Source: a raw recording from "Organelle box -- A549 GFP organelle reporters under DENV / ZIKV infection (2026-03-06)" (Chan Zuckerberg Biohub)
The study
Live A549 human lung adenocarcinoma cells, each well carrying one GFP-tagged organelle marker, were imaged in 3D every 6 hours on a spinning-disk confocal in two uninfected wells, one Dengue-infected well and one Zika-infected well per marker.

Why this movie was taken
It is one of 9 Dengue fields for ATP1B3, a plasma membrane marker; 9 Zika and 18 uninfected fields share its layout and fixed contrast. Nobody chose it for what it shows. Left: ATP1B3-GFP, a maximum projection that may not span the cells' whole depth, reduced in size, gamma 0.7; the brightest parts can saturate. Right: label-free phase, one plane, reconstructed from brightfield. No channel reports which cells are infected. Four frames, at 0, 6, 12 and 18 h after the first; filming began a few hours after virus was added, dose not given. 0.353 µm per pixel. Cells can move, divide or detach unseen between frames. Bleaching, drift and focus are uncorrected, and fields of one well may overlap and are not independent replicates.

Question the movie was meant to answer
Over 18 h in a Dengue-exposed well, do the distribution and brightness of ATP1B3-GFP, or the shape, number and arrangement of the cells, change, and if so how?

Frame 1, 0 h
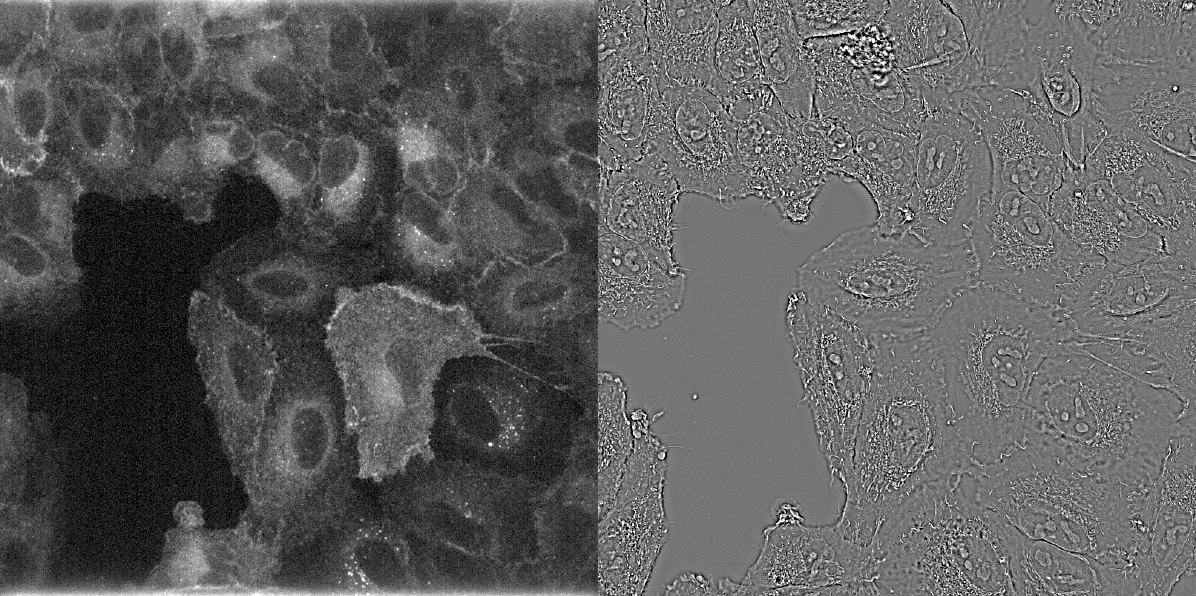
ATP1B3 is the β3 subunit of the Na⁺/K⁺-ATPase, a glycoprotein that pairs with the catalytic α subunit in the ER, helps it fold, and accompanies it through the Golgi to the plasma membrane, where the pump maintains the ion gradients that set cell volume and membrane potential. Dengue virus is known to replicate on remodelled ER and to exit through the secretory pathway, so infection could plausibly disturb this supply line, or cell adhesion and survival. No signal here identifies infected cells.

At this first time point the A549 cells form a flat, largely intact epithelial sheet around a cell-free gap, with clear nuclei and nucleoli in phase. ATP1B3-GFP outlines some cell borders, and one bright cell carries it across its whole surface, ruffled edge and thin trailing fibres. Other cells hold much of it in a perinuclear haze, probably ER and Golgi, and some in puncta that are probably endosomes or lysosomes. This uneven brightness probably reflects differing expression as well as trafficking, and it cannot be attributed to virus this early. A granular clump on the sheet and a knobbly protrusion at the gap's lower margin suggest a few dying or blebbing cells, which also occur in uninfected cultures.

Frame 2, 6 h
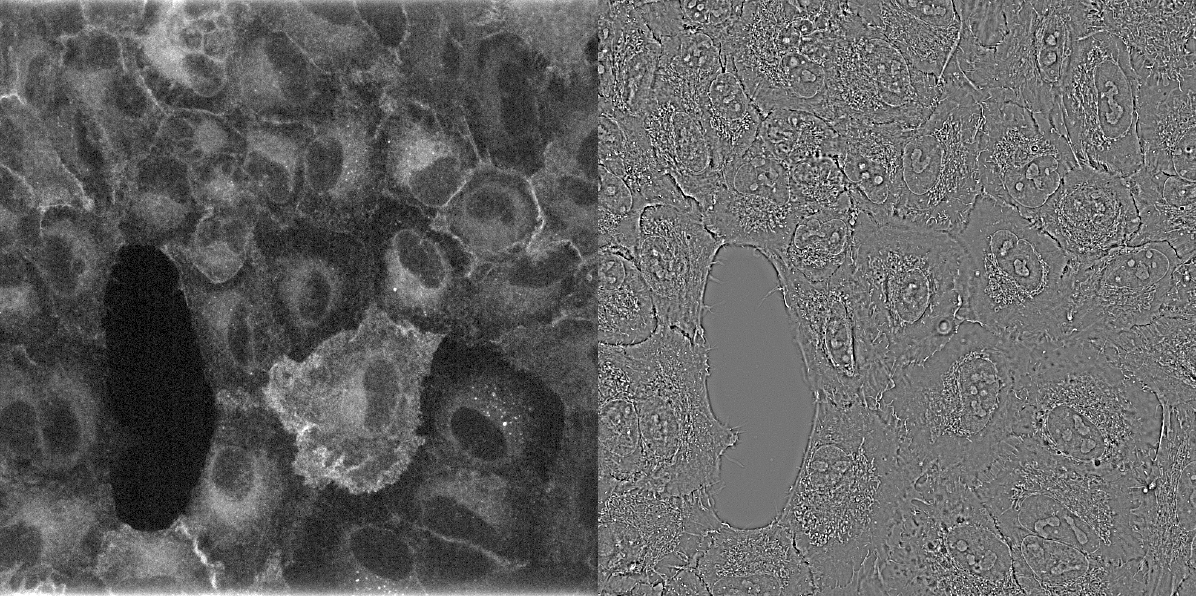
The epithelial sheet is closing its gap, so at this stage the cells in this Dengue-exposed well can still spread, migrate and hold together. The open area has shrunk to less than half, about 2,700 µm², and its ragged border is now a smooth oval lined by flattened cells. In other epithelia concave edges favour purse-string movement and convex ones lamellipodial crawling (PMC12527913), so this shape suggests tension shared across neighbours, perhaps with crawling; actin is unlabelled and six-hour gaps hide the mechanics. Division may also have contributed cells.

ATP1B3-GFP still marks borders and perinuclear pools, with no uniform brightness shift, but bright puncta are fewer than at 0 h, perhaps because less marker sits in endosomes or lysosomes; focus could contribute. The brightest cell has lost its trailing fibres and has ruffles along its lower margin, consistent with retraction and repolarisation. Two cells or clusters away from the gap have rounded unlabelled compartments, some holding nucleoli in phase, so lobed or multiple nuclei are likelier than vacuoles; lobed nuclei were already present at 0 h. The granular clump and the knobbly protrusion are no longer visible; dead material may have detached or blebs retracted. None of this distinguishes infection from ordinary monolayer growth.

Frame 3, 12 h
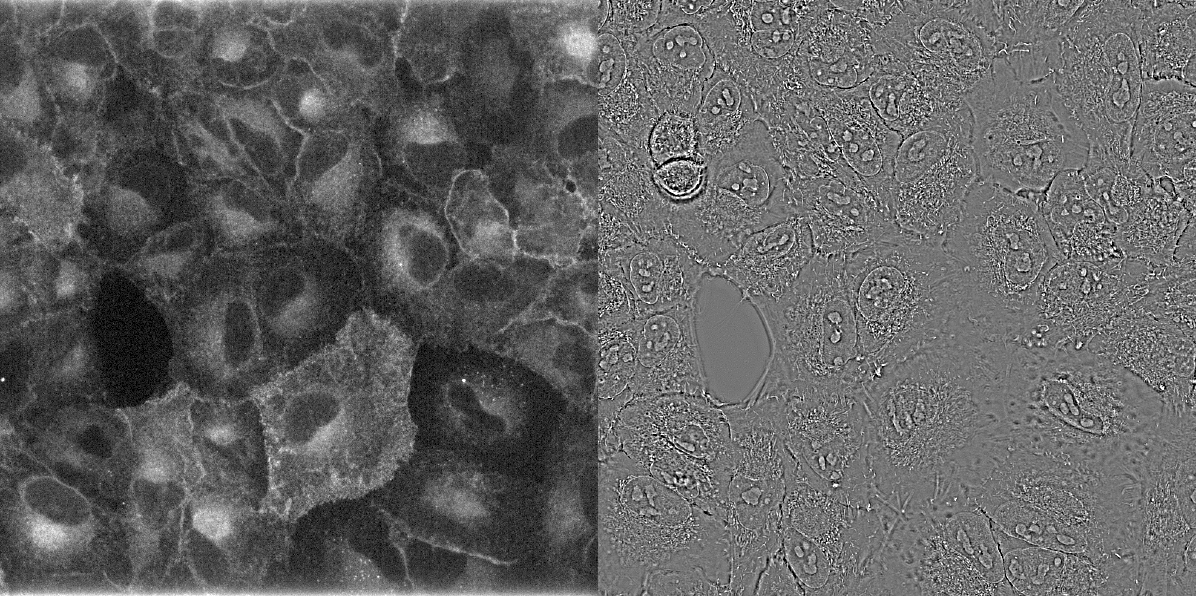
The sheet keeps healing, so cells in this Dengue-exposed well still move and hold together at 12 h. The gap has shrunk to about a third of its 6 h area, to roughly 900 µm², mostly because cells have filled its lower end; its margin remains smooth, as shared edge tension would predict. Near the gap, two rounded cells press together in phase. They could be daughters finishing division, but ATP1B3-GFP shows no matching rounded outlines, so they may express little marker or sit above the imaged depth, and cells detaching from the sheet would fit as well.

The brightest cell has spread into a broad polygon and lost its heavy ruffles, suggesting that it is settling among its neighbours. More cells now concentrate ATP1B3-GFP in a compact patch beside the nucleus, while borders remain labelled. That patch is probably Golgi or nearby ER and endosomes, and could reflect increased synthesis, slower export, or thicker cell bodies in a denser sheet. Virus-altered trafficking is possible, but this field cannot show it. The most divided cluster of rounded compartments seen at 6 h is no longer evident, although one cell there has two adjoining nuclei, each with nucleoli, which supports lobed or multiple nuclei over vacuoles.

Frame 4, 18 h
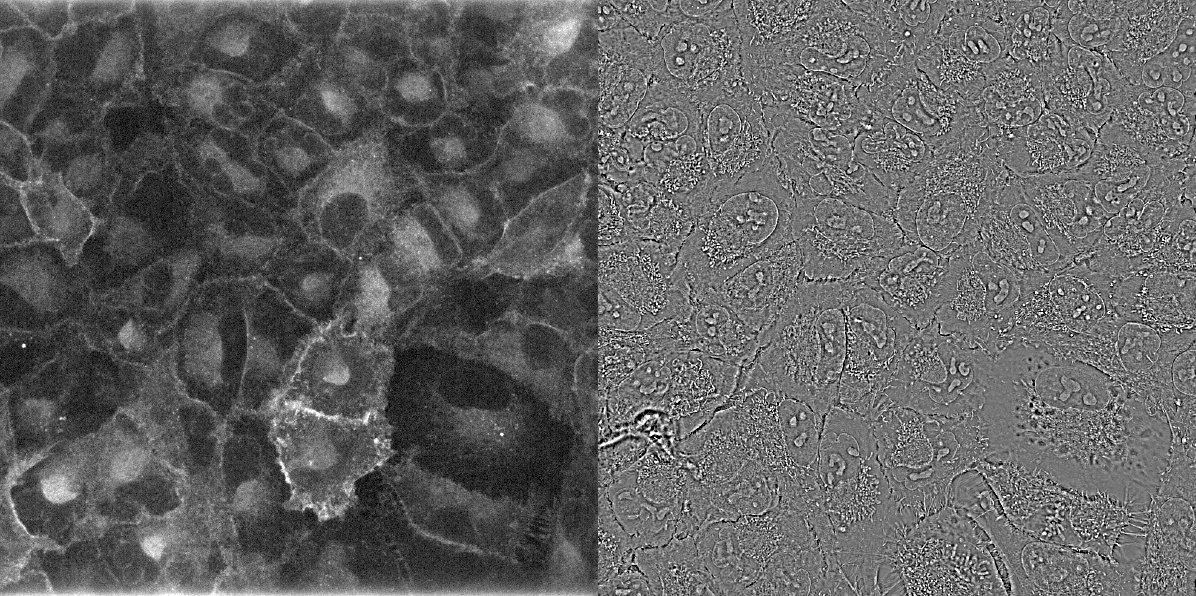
The sheet has sealed its gap by 18 h, and flattened cells now meet where it lay, so these cells have gone on spreading and holding together. The brightest cell has probably divided between frames: two smaller, similarly bright cells occupy its place, each with an indented nucleus and its own perinuclear pool. ATP1B3-GFP is intense along their shared border, where apposed membranes would add their signals, but about as bright along part of one daughter's outer margin, so ruffled or edge-on membrane may explain both. The rounded pair seen at 12 h is gone and flat cells fill that area, which fits respreading daughters or detachment.

Away from the closed gap, two dim cells have drawn in their margins, leaving smooth strips beside them, crossed in places by thin fibres. Short rod-like bodies replace clear nucleoli in both, so they may be entering mitosis, when cells are known to dismantle adhesions (PMC9106588); local retraction could look alike. Many cells keep a compact ATP1B3 patch beside or indenting the nucleus. Crowding and thicker cell bodies could explain this, as could slowed export. A refractile clump with strands below the closed gap, without a matching bright ATP1B3 body, may be a dying cell or debris. Over 18 h the field shows healing and crowding, with no widespread cell loss or loss of border label attributable to Dengue.

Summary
The Na⁺/K⁺-ATPase sets the ion gradients behind cell volume and membrane potential. Its β3 subunit, ATP1B3, is known to pair with the α subunit in the ER and travel through the Golgi to the plasma membrane. At 0 h the A549 sheet surrounded a wide gap, and ATP1B3-GFP marked cell borders, perinuclear pools and scattered puncta, at levels differing greatly between cells. By 6 h spreading cells had reduced the gap to a smooth oval of about 2,700 µm², and puncta were fewer. By 12 h about a third of that oval remained, and a rounded pair, without a matching ATP1B3 outline, was either dividing or detaching. By 18 h the gap had closed and recognisable nuclei had risen from about 31 to 57. The brightest cell lost its trailing fibres by 6 h, flattened by 12 h and had probably divided by 18 h, when two dim cells were retracting their margins, perhaps entering mitosis. More cells gathered ATP1B3 beside the nucleus, while many borders stayed labelled. Growth and healing dominated, with at most scattered cell death.

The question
The movie answers the descriptive question partly, and the Dengue question not at all. Arrangement clearly changed: the gap narrowed at 6 and 12 h and closed by 18 h, while cells became more numerous and crowded. Mean ATP1B3-GFP over cells showed no sustained change. Puncta fell by about half, but also fell in three uninfected fields. Outside the brightest cell, prominent juxtanuclear patches rose from 6 to 14, roughly in step with cell number. Similar patches occur in those uninfected fields, and two other Dengue fields ended with fewer than this one. Gap narrowing and fibre-bridged retraction also occur without virus. Crowding therefore suffices, but the uninfected fields examined were sparser, and bleaching, focus and saturation limit comparison, so virus-altered trafficking remains open. Attribution needs density-matched uninfected fields and an infection marker.

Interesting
1. Many 18 h cells have kidney-shaped nuclei, with an ATP1B3 patch often in or beside the indentation. Crowded Golgi or ER could press on the nucleus; nuclear folds increase with density in another epithelial line (PMC13650492). Flavivirus-remodelled ER could too, since Zika concentrates ER beside the nucleus (PMC10754076). I am fairly sure of the association, unsure of its cause. Test: score nuclei blind against density in uninfected wells, then stain for Dengue NS3 or dsRNA with Golgi and ER markers.

2. A dim cell beside the brightest one remains unusually large and flat. It loses most of its ATP1B3 puncta over 18 h, while dark droplets, a few beside the nucleus at 6 h, become more numerous by 12 and 18 h. It could be polyploid or senescent, with lipid droplets or vacuoles. Its size is clear; the rest is a guess. Test: DNA content, senescence markers and lipid dye.

3. The probable daughters of the brightest cell share an intense ATP1B3 border. β-subunit-mediated adhesion, shown for β1 (PMC6539428), could enrich it, but part of an outer margin is about as bright, which favours ruffles or edge-on membrane. Confidence is low. Test: 3D line profiles normalised to a membrane dye, and mixed-expression cultures.

